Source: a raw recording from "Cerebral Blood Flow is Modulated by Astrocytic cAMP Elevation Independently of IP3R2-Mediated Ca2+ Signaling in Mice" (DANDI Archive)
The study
The authors ask whether raising cAMP in mouse cortical astrocytes changes blood vessel diameter, and whether any effect needs calcium release through IP3R2. Astrocytes express bPAC, a bacterial adenylyl cyclase that makes cAMP under blue light, delivered by AAV.

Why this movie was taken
It is one of many recordings from bPAC and control mice and was not chosen for what it shows. Female, about 12 weeks, awake; somatosensory cortex seen from above with a one-photon macroscope. The file's strain field names an Itpr2 mutant line, but the caption does not call this mouse a knockout, so its IP3R2 genotype is unsure. Albumin-mScarlet labels plasma, so surface vessels are bright. Left: fluorescence. Right: smoothed change from the first 14 s (mid-grey none, black -5%, white +5%). Bright lines on both walls mean widening, dark lines narrowing, one of each movement. Clip 0 to 89.4 s, 0.6 s per frame (3 raw frames averaged), an excerpt of a longer recording. Blue light 14.2 to 15.2 s; dimming of all vessels during it is light leak. Sideways shifts and broad brightness changes were corrected; slow even brightening of vessels can come from background bleaching. Scale not recorded.

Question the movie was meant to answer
Does the diameter of surface vessels change after the blue-light pulse, and if so which vessels, in which direction, when and for how long?

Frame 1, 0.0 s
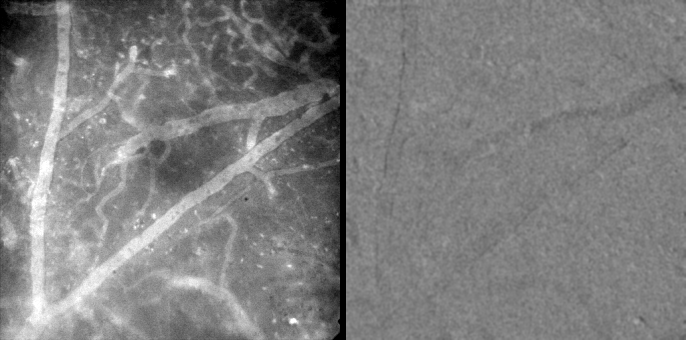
The pial vessels on the surface of the somatosensory cortex carry blood to and from the tissue below, and albumin-mScarlet in the plasma fills their lumens. Two long, straight, evenly wide vessels that meet near one corner of the field are probably arterioles: both give off short side branches, some ending bluntly as if diving into the cortex. The broader vessel between them, joined by thinner winding ones, is probably a vein, though flow direction is not visible here.

Arteriole diameter depends on the tone of ring-shaped smooth muscle. Astrocytes, unlabelled here, wrap vessels within the cortex with endfeet and form the limiting layer beneath the pial vessels. In other work they release vasoactive signals such as prostaglandins and potassium. The blue pulse at 14.2 s should make bPAC raise astrocytic cAMP, testing whether that alone alters tone.

The network is now at its unstimulated, awake baseline. The change map is nearly flat, with a thin dark line mainly on one wall of each probable arteriole and slight darkening across the probable vein. One-sided lines fit a small displacement better than narrowing, although a slightly smaller calibre than the baseline average is possible. Awake arterioles usually fluctuate spontaneously, so a later response must exceed such drift.

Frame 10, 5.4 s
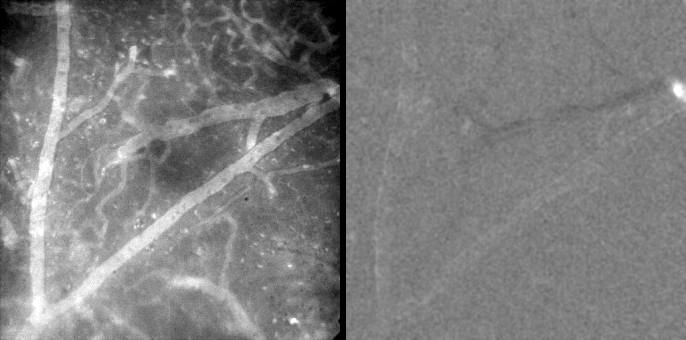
Both probable arterioles already swing between narrow and wide on their own, well before the blue pulse. Dark lines border both walls of each at 1.2 to 1.8 s, when calibre is nearly 5% below the pre-pulse average. They have gone by 2.4 s, bright pairs mark a widening of about 4% at 3.0 s, and dark pairs return at 4.2 s. The vein shows no matching pair and keeps its width, which argues against a focus shift. Smooth muscle in the two vessels probably tightened and relaxed together under a shared drive, such as spontaneous vasomotion or arousal-linked noradrenaline; behaviour is not shown. The one-sided lines at 0.0 s, which I read as displacement, may have been the start of this narrowing. By 5.4 s, faint bright edges suggest at most slight widening.

The probable vein changes differently: its lumen brightens at 3.6 s and darkens along one side by 5.4 s. Shifting plasma and red-cell streams could do this without a calibre change. The spot at its end near the arteriole, dark at 2.4 s and bright by 5.4 s, may be a plasma-rich pocket or a local shift.

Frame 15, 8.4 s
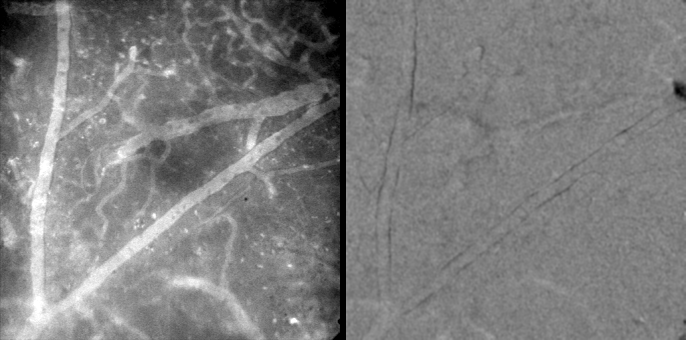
Both probable arterioles look narrower twice more before any blue light: dark lines pair along their walls at 6.6 s, nearly vanish by 7.2 to 7.8 s, and return at 8.4 s. Reversal within about 0.6 s is fast for smooth muscle, whose vasomotion in awake cortex usually cycles over roughly ten seconds. My earlier reading of a tone change driven by vasomotion or noradrenaline is therefore weakened. Undersampled heartbeat or breathing pulsation, or slight tissue or focus movement, may explain the pairs better; faint texture across the tissue at 6.6 s favours some movement. A sustained change after the pulse would be more convincing than any of these flickers.

The probable vein again behaves differently. A thin winding vessel leading to its bright end brightens at 6.0 and 7.8 s, and that end darkens by 8.4 s. This fits a tributary feeding alternating plasma-rich and red-cell-rich blood into the vein, mixing unevenly there, rather than a calibre change.

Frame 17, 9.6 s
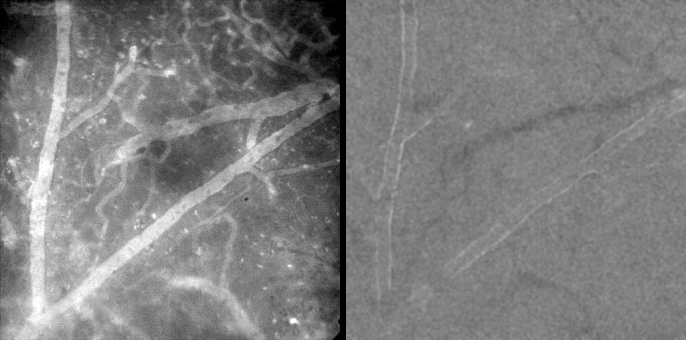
Both probable arterioles swing from slightly narrow to slightly wide, about 4.6 s before the blue pulse, so bPAC activation cannot be the cause. The dark wall pairs fade unevenly at 9.0 s, and by 9.6 s bright lines border both walls of each vessel and extend onto a side branch. The swing, about 8% of calibre from 8.4 to 9.6 s, matches the one between 1.8 and 3.0 s in size, so it looks like another cycle of the same spontaneous activity. A common relaxation of smooth muscle, perhaps driven by local neural activity or a movement-linked change in arousal, would fit, though behaviour is not shown. With a single wide frame, pulsation or slight focus movement remains possible.

The probable vein instead dims along its lumen from 9.0 s, without paired wall lines. Red cells displacing labelled plasma could explain this, possibly as flow changes, but narrowing is not shown. The dark pocket at its end has largely gone by 9.0 s, consistent with passing, unevenly mixed blood.

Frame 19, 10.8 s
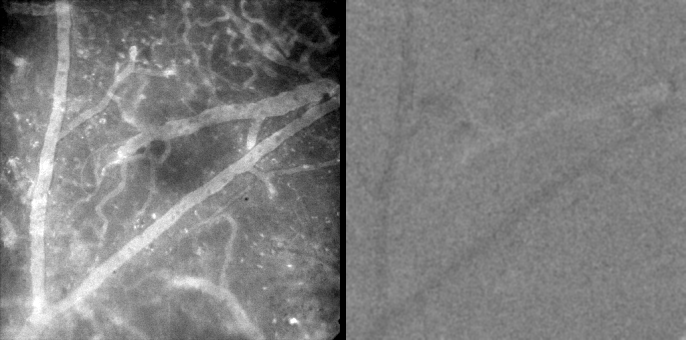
Both probable arterioles stay slightly wide for a second frame, then return close to baseline calibre, still over 3 s before the blue pulse. The bright wall lines persist at 10.2 s, patchier along the vessel with the long side branch, and are gone by 10.8 s. Two wide frames in a row make a one-frame artefact less likely than I allowed at 9.6 s. However, the loss within about 0.6 s is quick for smooth muscle regaining tone, so pulsation or a small focus shift remains possible.

At 10.8 s both arteriole lumens dim diffusely without sharp dark wall lines, so this is not clear narrowing. The probable vein does the reverse, going from dim through near neutral at 10.2 s to faintly bright. Changing proportions of red cells and labelled plasma could produce this, but so could a slight focus change acting on vessels at different depths. Neither vessel type shows a sustained calibre change before stimulation.

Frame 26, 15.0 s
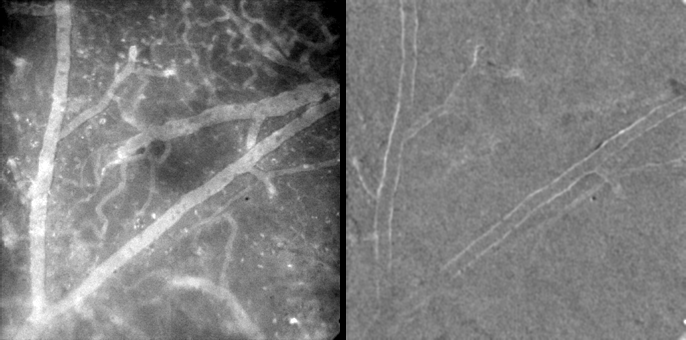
Both probable arterioles widen during the blue pulse, slightly more than in any earlier swing. At 15.0 s, 0.8 s after light onset, strong bright lines border both walls, calibre is about 8% above the pre-pulse average, and the lines follow the side branches, including one with a blunt, probably diving end. The probable vein shows no matching pair, so smooth muscle relaxing along the arteriolar tree fits best. Light leak should dim vessels, not brighten their walls.

bPAC is not yet shown to be the cause. A dilation without light began at 12.0 s, peaked at about 6% at 12.6 s, 3 s after the peak at 9.6 s, and had gone by 13.8 s. Faint wall pairs were back at 14.4 s, only 0.2 s into the light and probably too soon for cAMP to build up and signal to muscle. A spontaneous fluctuation, arousal by the light, or direct relaxation of smooth muscle by blue light, known from mice without any light-sensitive protein [PMC5290324], could contribute. Persistence after the pulse is the next test.

The vein's lumen brightens at 12.6 to 13.8 s without wall lines, strongest just after that arteriolar peak, again fitting changing plasma content.

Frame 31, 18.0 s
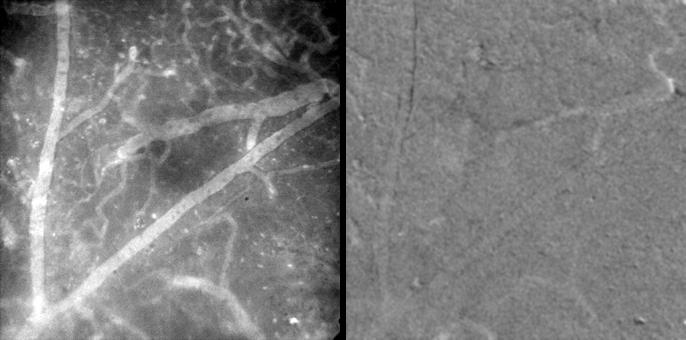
The arteriolar dilation peaks and then ends, so smooth muscle relaxes only briefly. Bright lines on both walls of the two probable arterioles are strongest at 15.6 s, 0.4 s after the light goes off, when calibre is about 12% above the pre-pulse average, and they extend along the side branches. They weaken by 16.2 s, are faint at 16.8 s and have gone by 18.0 s, when both vessels are 2 to 3% below that average, no more than the earlier swings.

This is the largest widening so far, about twice the one at 12.6 s, but it fails the persistence test I set. In neurons, currents driven by bPAC's cAMP peak about 1.2 s after a flash and take about 10 s to halve [PMC8522238], so a response over within about 3 s fits arousal by the light, direct light-induced relaxation or spontaneous fluctuation at least as well. A control mouse given the same pulse also dilated, by about 3%, at this moment. The peaks at 9.6, 12.6 and 15.6 s are also 3 s apart, so part of it may be the next beat of an ongoing rhythm. A slower cAMP effect could still follow.

The probable vein's lumen brightens diffusely from 15.6 s, strongest around 16.2 s, then fades. More labelled plasma arriving, perhaps with faster flow, could explain this. A winding tributary brightens into its end by 18.0 s, supporting uneven mixing there.

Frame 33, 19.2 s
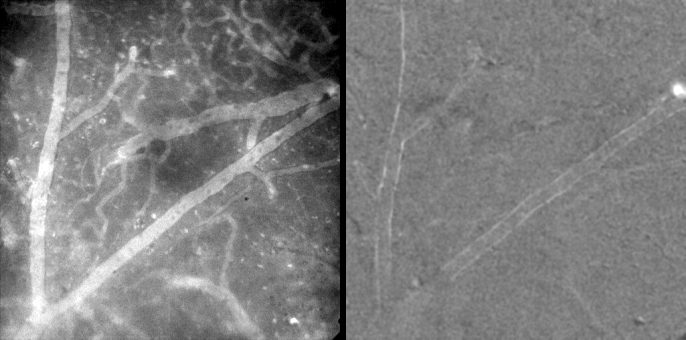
Both probable arterioles widen again about 4 s after the light goes off, so the return to baseline at 18.0 s was not the end of their activity. They are still near baseline calibre at 18.6 s, but by 19.2 s thin bright lines border both walls of each and reach a side branch. The probable vein has no matching pair, so a shared loss of smooth muscle tone fits. The timing would suit a slower astrocytic cAMP effect, but similar one- or two-frame widenings came before the pulse. Onset within 0.6 s also still allows pulsation or a slight focus shift, so only persistence would favour bPAC.

The probable vein's lumen fades from faintly bright to near neutral, while its end near the arteriole flips from partly dark to intensely bright. A plasma-rich pocket replacing red-cell-rich blood where the winding tributary joins probably explains this local jump, which says little about calibre.

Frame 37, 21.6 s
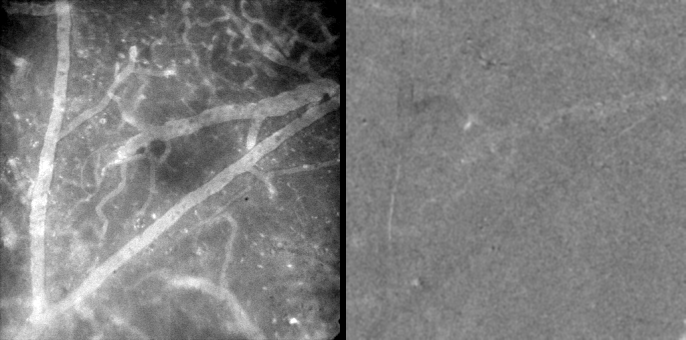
The arteriolar dilation builds and then reverses, so smooth muscle relaxes for only about 2 s. In both probable arterioles the paired bright wall lines strengthen from 19.2 s through 19.8 to 20.4 s and outline side-branch origins. They are faint by 21.0 s and nearly gone by 21.6 s, leaving a short line on one wall of each. This ordered rise over three frames makes a one-frame focus shift or pulsation less likely than I allowed at 19.2 s.

Persistence again fails. Widenings near 10, 12, 15.6 and now 20 s look more like repeated, irregular swings in tone, probably vasomotion or arousal, than a sustained cAMP effect, although bPAC could still be enlarging the swings.

The probable vein's lumen, darker along part of its length at 19.8 s, brightens diffusely by 21.0 s without wall lines. A similar brightening followed the previous arteriolar peak, so dilation may send more plasma downstream, but this link is a guess. The intense pocket at its end has gone by 19.8 s, supporting transient mixing.

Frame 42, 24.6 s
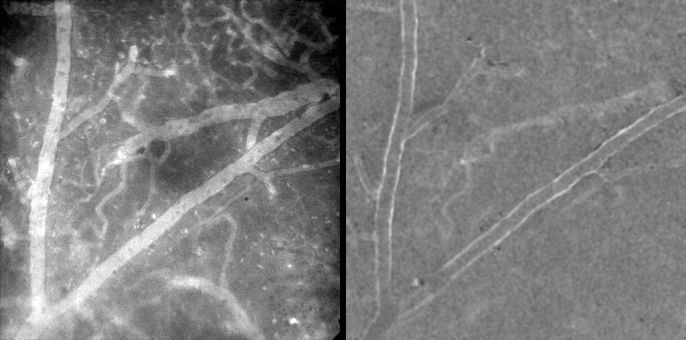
Smooth muscle along both probable arterioles relaxes again, and this time the vessels are still widening at 24.6 s, about 9 s after the light went off. Paired bright wall lines reappear at 22.2 s, strengthen over the next five frames with only a brief plateau around 23.4 s, and reach the side branches, including the long one by 24.0 to 24.6 s. This gradual, coordinated rise looks like a real loss of tone and is hard to explain by pulsation or a focus shift.

My view at 21.6 s that persistence had failed was premature. The slow build fits a delayed astrocytic cAMP effect, perhaps through vasodilators such as prostaglandins or potassium, but a larger vasomotion or arousal swing could look the same until we see how long it lasts.

The winding tributary brightens by 22.8 s and the probable vein's lumen more clearly by 23.4 s, without paired wall lines. More labelled plasma arriving downstream is plausible; venous widening is not shown.

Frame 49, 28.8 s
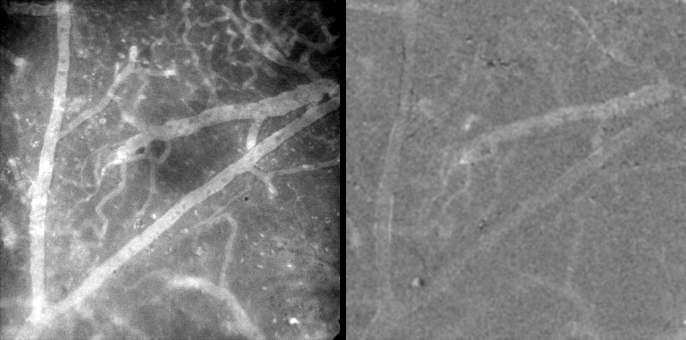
Smooth muscle along both probable arterioles stays relaxed for several more seconds, then regains tone in steps. Paired bright wall lines are strongest at 25.8 s, when calibre is about 13% above the pre-pulse average, and are little weaker at 26.4 s. Calibre then drops to about 8% by 27.0 s, holds there until 28.2 s, and falls to near baseline at 28.8 s. At about 6 s, this is the longest widening so far, and its slow build fits a real change in tone, although the last fall, within 0.6 s, is quick for smooth muscle and may include pulsation.

It partly passes the persistence test: a delayed, transient effect of astrocytic cAMP is plausible. However, one slow vasomotion or arousal swing could also last this long, and one trial cannot separate them.

The probable vein's lumen and its winding tributaries grow brighter through the dilation and are brightest as the arterioles close, without clear paired wall lines. This third brightening in the wake of an arteriolar dilation since the pulse strengthens my guess that more labelled plasma arrives downstream. Both arteriole lumens are also diffusely brighter at 28.8 s, so background bleaching may contribute.

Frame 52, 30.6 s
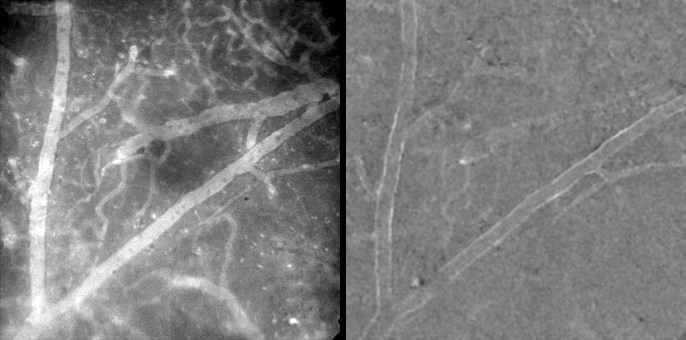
Smooth muscle along both probable arterioles briefly overshoots into slight constriction, then relaxes again, about 15 s after the light. Thin dark lines pair along stretches of both walls at 29.4 s. They have mostly gone by 30.0 s, when faint bright edges appear near a branch point of one vessel while the other is still partly dark-edged. By 30.6 s, bright lines border both walls of each vessel and reach the side branches.

Tone had therefore recovered fully, and slightly more, before this new dilation. That fits an oscillation better than one lasting cAMP-driven relaxation, and widenings near 15.6, 20, 25 and now 30 s are roughly 5 s apart. Vasomotion or arousal could drive this, with bPAC perhaps enlarging the swings. The reversal within about 1.2 s is fast, so pulsation or focus may contribute.

The probable vein's lumen fades to near neutral by 30.0 s. Such reversal makes the bleaching I suggested at 28.8 s unlikely; changing plasma content fits better.

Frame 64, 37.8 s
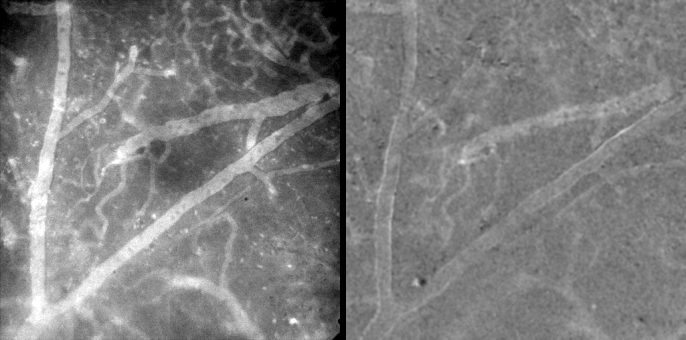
Smooth muscle along both probable arterioles partly regains tone, then relaxes strongly again, about 20 s after the light. Calibre is still about 3% above the pre-pulse average at 31.8 s, with faint, mostly one-sided wall lines. Bright pairs are back by 32.4 s, are strongest at 34.8 to 36.0 s, when calibre is about 13% above that average and the side branches are outlined, and have mostly gone by 37.8 s. This slow rise and quicker fall over about 6 s fits a real tone change.

The peak again comes about 5 s after the last, so an oscillation continues, now on a raised average calibre. These swings are about twice as large as those before the pulse, so bPAC might be relaxing the vessels or amplifying the swings, but spontaneous vasomotion or arousal could too.

The probable vein's lumen follows the arterioles with a delay: it brightens at 31.2 s, just after the dilation at 30.6 s, dims by 32.4 s, then builds to its brightest at 36.6 to 37.8 s, after the arteriolar peak. It shows no sharp wall pairs. More labelled plasma arriving downstream shortly after each dilation fits this sequence.

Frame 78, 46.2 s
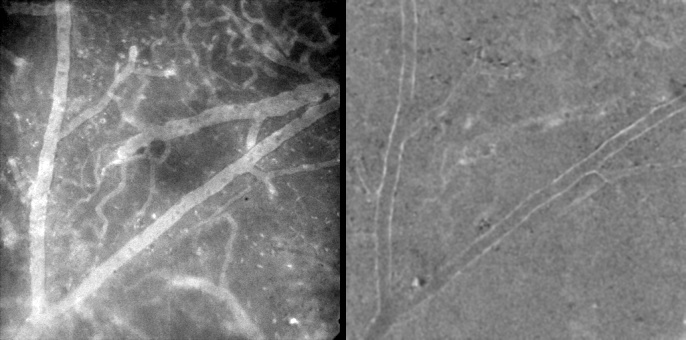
Smooth muscle along both probable arterioles regains full tone at 38.4 s, then gives a series of small, irregular dilations up to about 31 s after the light. Calibre rises by about 4% at 39.6 s and settles at 40.2 to 40.8 s, when only faint wall lines remain. Bright pairs border both vessels at 42.0 s, at about 7%, and have gone by 43.2 s, when one vessel has short dark-edged stretches. A further widening of about 5% at 44.4 s fades only partly before wall pairs strengthen again at 46.2 s, reaching the side branches.

Successive peaks are now 2 to 4 s apart, so the 5 s rhythm I suggested was too regular. Irregular vasomotion or arousal fits better. The returns to baseline at 38.4 and 43.2 s show that tone can still recover fully, but they are brief and the vessels are widened for most of the interval, so a modest lasting relaxation under the swings is still possible.

The probable vein and winding tributaries fade by 39.6 s, brighten together at 42.6 to 43.2 s, about 1 s after the arterioles peak, and fade again. That reversal argues against bleaching, and the delay fits more plasma arriving downstream better than a focus shift, which would change both vessel types in the same frame.

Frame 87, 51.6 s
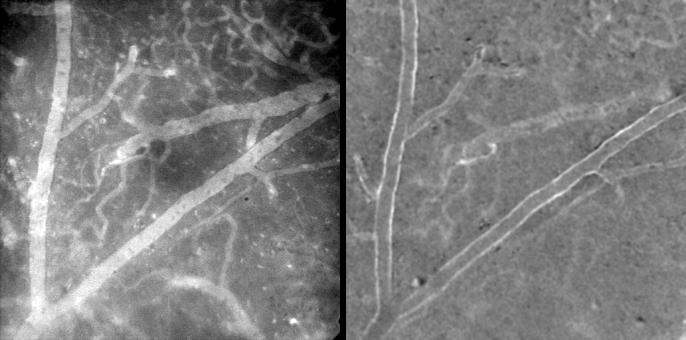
Smooth muscle along both probable arterioles relaxes further and is still relaxed about 36 s after the light went off. The paired wall lines strengthen at 46.8 s and weaken by 48.0 s, but calibre stays about 7% above the pre-pulse average. The lines then build from 49.2 s to their strongest of this interval at 51.6 s, when calibre is about 16% above that average, outlining the side branches as far as a blunt, probably diving end. That gradual build over more than 2 s fits a real loss of tone, and the incomplete recovery at 48.0 s suggests two swings partly merging.

A late astrocytic effect is possible. cAMP from a one-second pulse would probably be declining by now, but its target kinase can stay active longer: in neurons, a 2 s flash to a related light-driven cyclase raised PKA activity for about 10 min [PMC8522238]. A larger spontaneous vasomotion or arousal swing fits as well.

The probable vein and its winding tributaries brighten by 48.0 s, just after the first arteriolar peak, dim slightly, and brighten again as the arterioles widen. More labelled plasma could explain it; venous widening is not clear.

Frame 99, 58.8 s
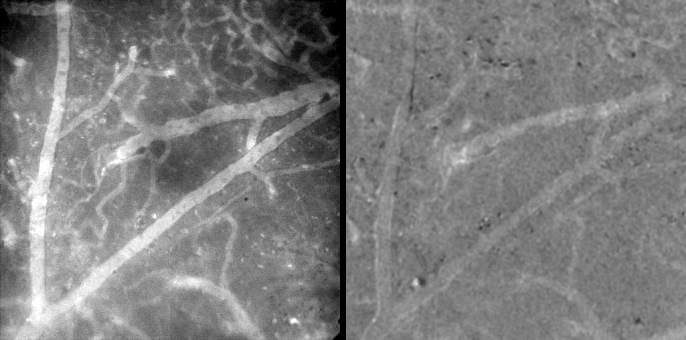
Smooth muscle along both probable arterioles reaches its most relaxed state so far, about 16% above pre-pulse calibre, and then regains tone quickly. The paired wall lines are strong at 52.2 s, weaken at 52.8 s while calibre stays about 11% up, and are at their strongest again from 54.6 to 55.8 s along with the side branches. They remain clear at 56.4 s. By 57.0 s calibre has dropped to about 6%, and at 58.8 s, about 44 s after the light went off, it is at baseline; a short dark line on one wall of one vessel is too little to call constriction.

Counted from 46.2 s, since recovery at 48.0 s was incomplete, this dilation lasts about 10 s, so the 6 s episode ending near 28.8 s is no longer the longest. Several swings probably merged before tone recovered. Variable vasomotion or arousal could do this, and so could slow astrocytic signalling downstream of cAMP; the timing alone does not decide.

The probable vein brightens with the dilation and is brightest at 56.4 s, about 1 s after the widest arterioles, again without clear paired wall lines. More plasma arriving downstream still fits.

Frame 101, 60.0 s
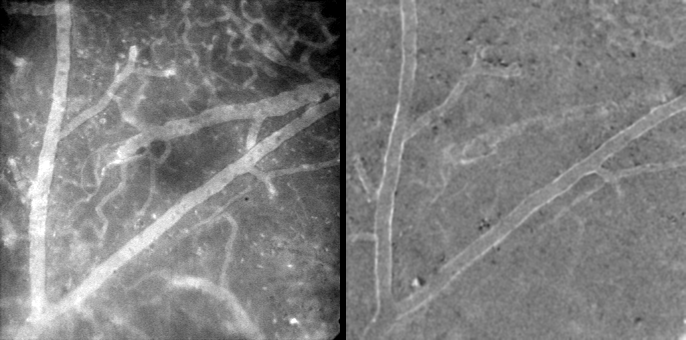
Smooth muscle along both probable arterioles relaxes again about 45 s after the light went off, barely a second after calibre had returned to baseline. At 59.4 s wall lines are still partial: the vessel with the long side branch has short bright stretches beside a fading dark one, and the other vessel shows little. By 60.0 s bright pairs border both walls of each vessel and follow several side branches, and calibre is about 9% above the pre-pulse average. That near-simultaneous change across separate branches fits a shared drive, such as vasomotion or arousal. A one-second cAMP pulse alone would hardly time a fresh swing this late, although lasting signalling downstream of it could still bias tone. With only one wide frame, pulsation or focus may add to its speed.

The probable vein fades as the arterioles open, about 1 s after they were narrowest, and the bright patch at its blind-looking end, where winding tributaries join, shrinks to a thin rim. Less plasma arriving after the brief closure, with uneven mixing, would fit. This quick fading makes bleaching an unlikely cause.

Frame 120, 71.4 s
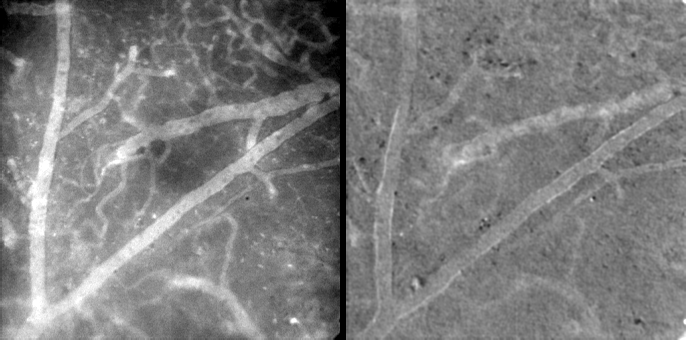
Smooth muscle along both probable arterioles stays partly relaxed throughout this interval and never regains full tone. At 61.2 to 61.8 s the wall lines are faint and patchy, but calibre is still 3 to 5% above the pre-pulse average. Bright pairs border both vessels at 63.6, 66.0, 67.8 and 69.6 s and reach the side branches; the widest point, about 13%, comes at 69.0 s, about 54 s after the light. A partial closure at 64.8 s separates two dilations. By 71.4 s the lines are weaker and mostly one-sided, with calibre about 5% up.

The vessels now spend far more time widened than before the pulse, and their average from 60 to 70 s is about 9% above it. A slow fall in average tone under the swings, perhaps downstream of astrocytic cAMP, is therefore a fair reading of the movement. Drifting arousal or larger spontaneous vasomotion fits equally well; matched control trials would be needed.

The probable vein brightens across its lumen from 63.6 s, trailing the arteriolar swings, and is brightest at 71.4 s. Downstream plasma arriving after each dilation fits; venous widening is not clear.

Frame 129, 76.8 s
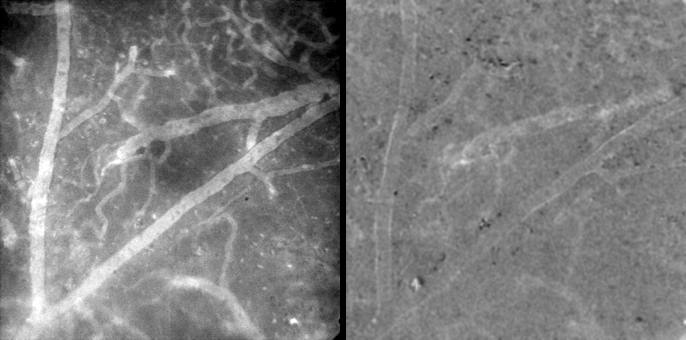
Smooth muscle along both probable arterioles regains most of its tone, then relaxes twice more in short swings, about 58 and 60 s after the light went off. By 72.0 s wall lines are faint, with a dark stretch on one wall near a branch. At 73.2 s strong bright pairs border both vessels and outline the side branches, with calibre about 12% above the pre-pulse average. They are largely gone by 74.4 s, return at about 7% by 75.6 s, and are thin and partial by 76.8 s. The shared timing fits a common drive such as vasomotion or arousal, but changes this fast leave room for pulsation or focus movement. Even the narrowest frame, at 74.4 s, is no narrower than the pre-pulse average and the mean is about 6% above it, so the fall in average tone I considered at 71.4 s continues, though smaller.

The probable vein seems to alternate with the arterioles, brighter at 72.0 and 74.4 s and dimmer at 73.2 and 75.6 s, without clear paired wall lines. A delay of about 1 s behind swings 2.4 s apart would look exactly like this, so it fits blood richer in plasma arriving shortly after each dilation. The quick reversal argues against bleaching.

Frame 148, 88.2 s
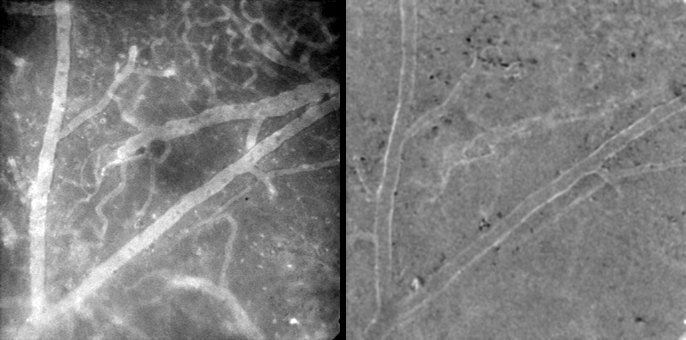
Smooth muscle along both probable arterioles relaxes in several swings, briefly tightens to slight constriction, and relaxes again about 73 s after the light. Soft paired wall lines appear at 78.6 s, calibre reaches about 8% above the pre-pulse average at 79.8 s, and the strongest dilation, about 10% with side branches outlined, comes at 81.6 s. The lines shrink to partial ones by 82.8 s, and a smaller widening follows at 84.0 s. At 85.2 to 85.8 s calibre is about 3% below that average, with short dark edges, although the lumens look diffusely bright; more labelled plasma explains that brightness better than widening. By 88.2 s bright pairs follow both vessels onto their side branches again, at about 7%.

The return of full tone after more than 20 s of partial relaxation shows that the raised calibre can reverse. Recurring vasomotion or arousal fits these late swings well, and this one trial cannot assign them to bPAC.

The probable vein and its winding tributaries brighten from 78.6 s and fade by 88.2 s, when the vein keeps faint lines along parts of both margins. Its overall width hardly changes, so venous widening is not shown; a focus shift could sharpen both these and the arteriolar lines.

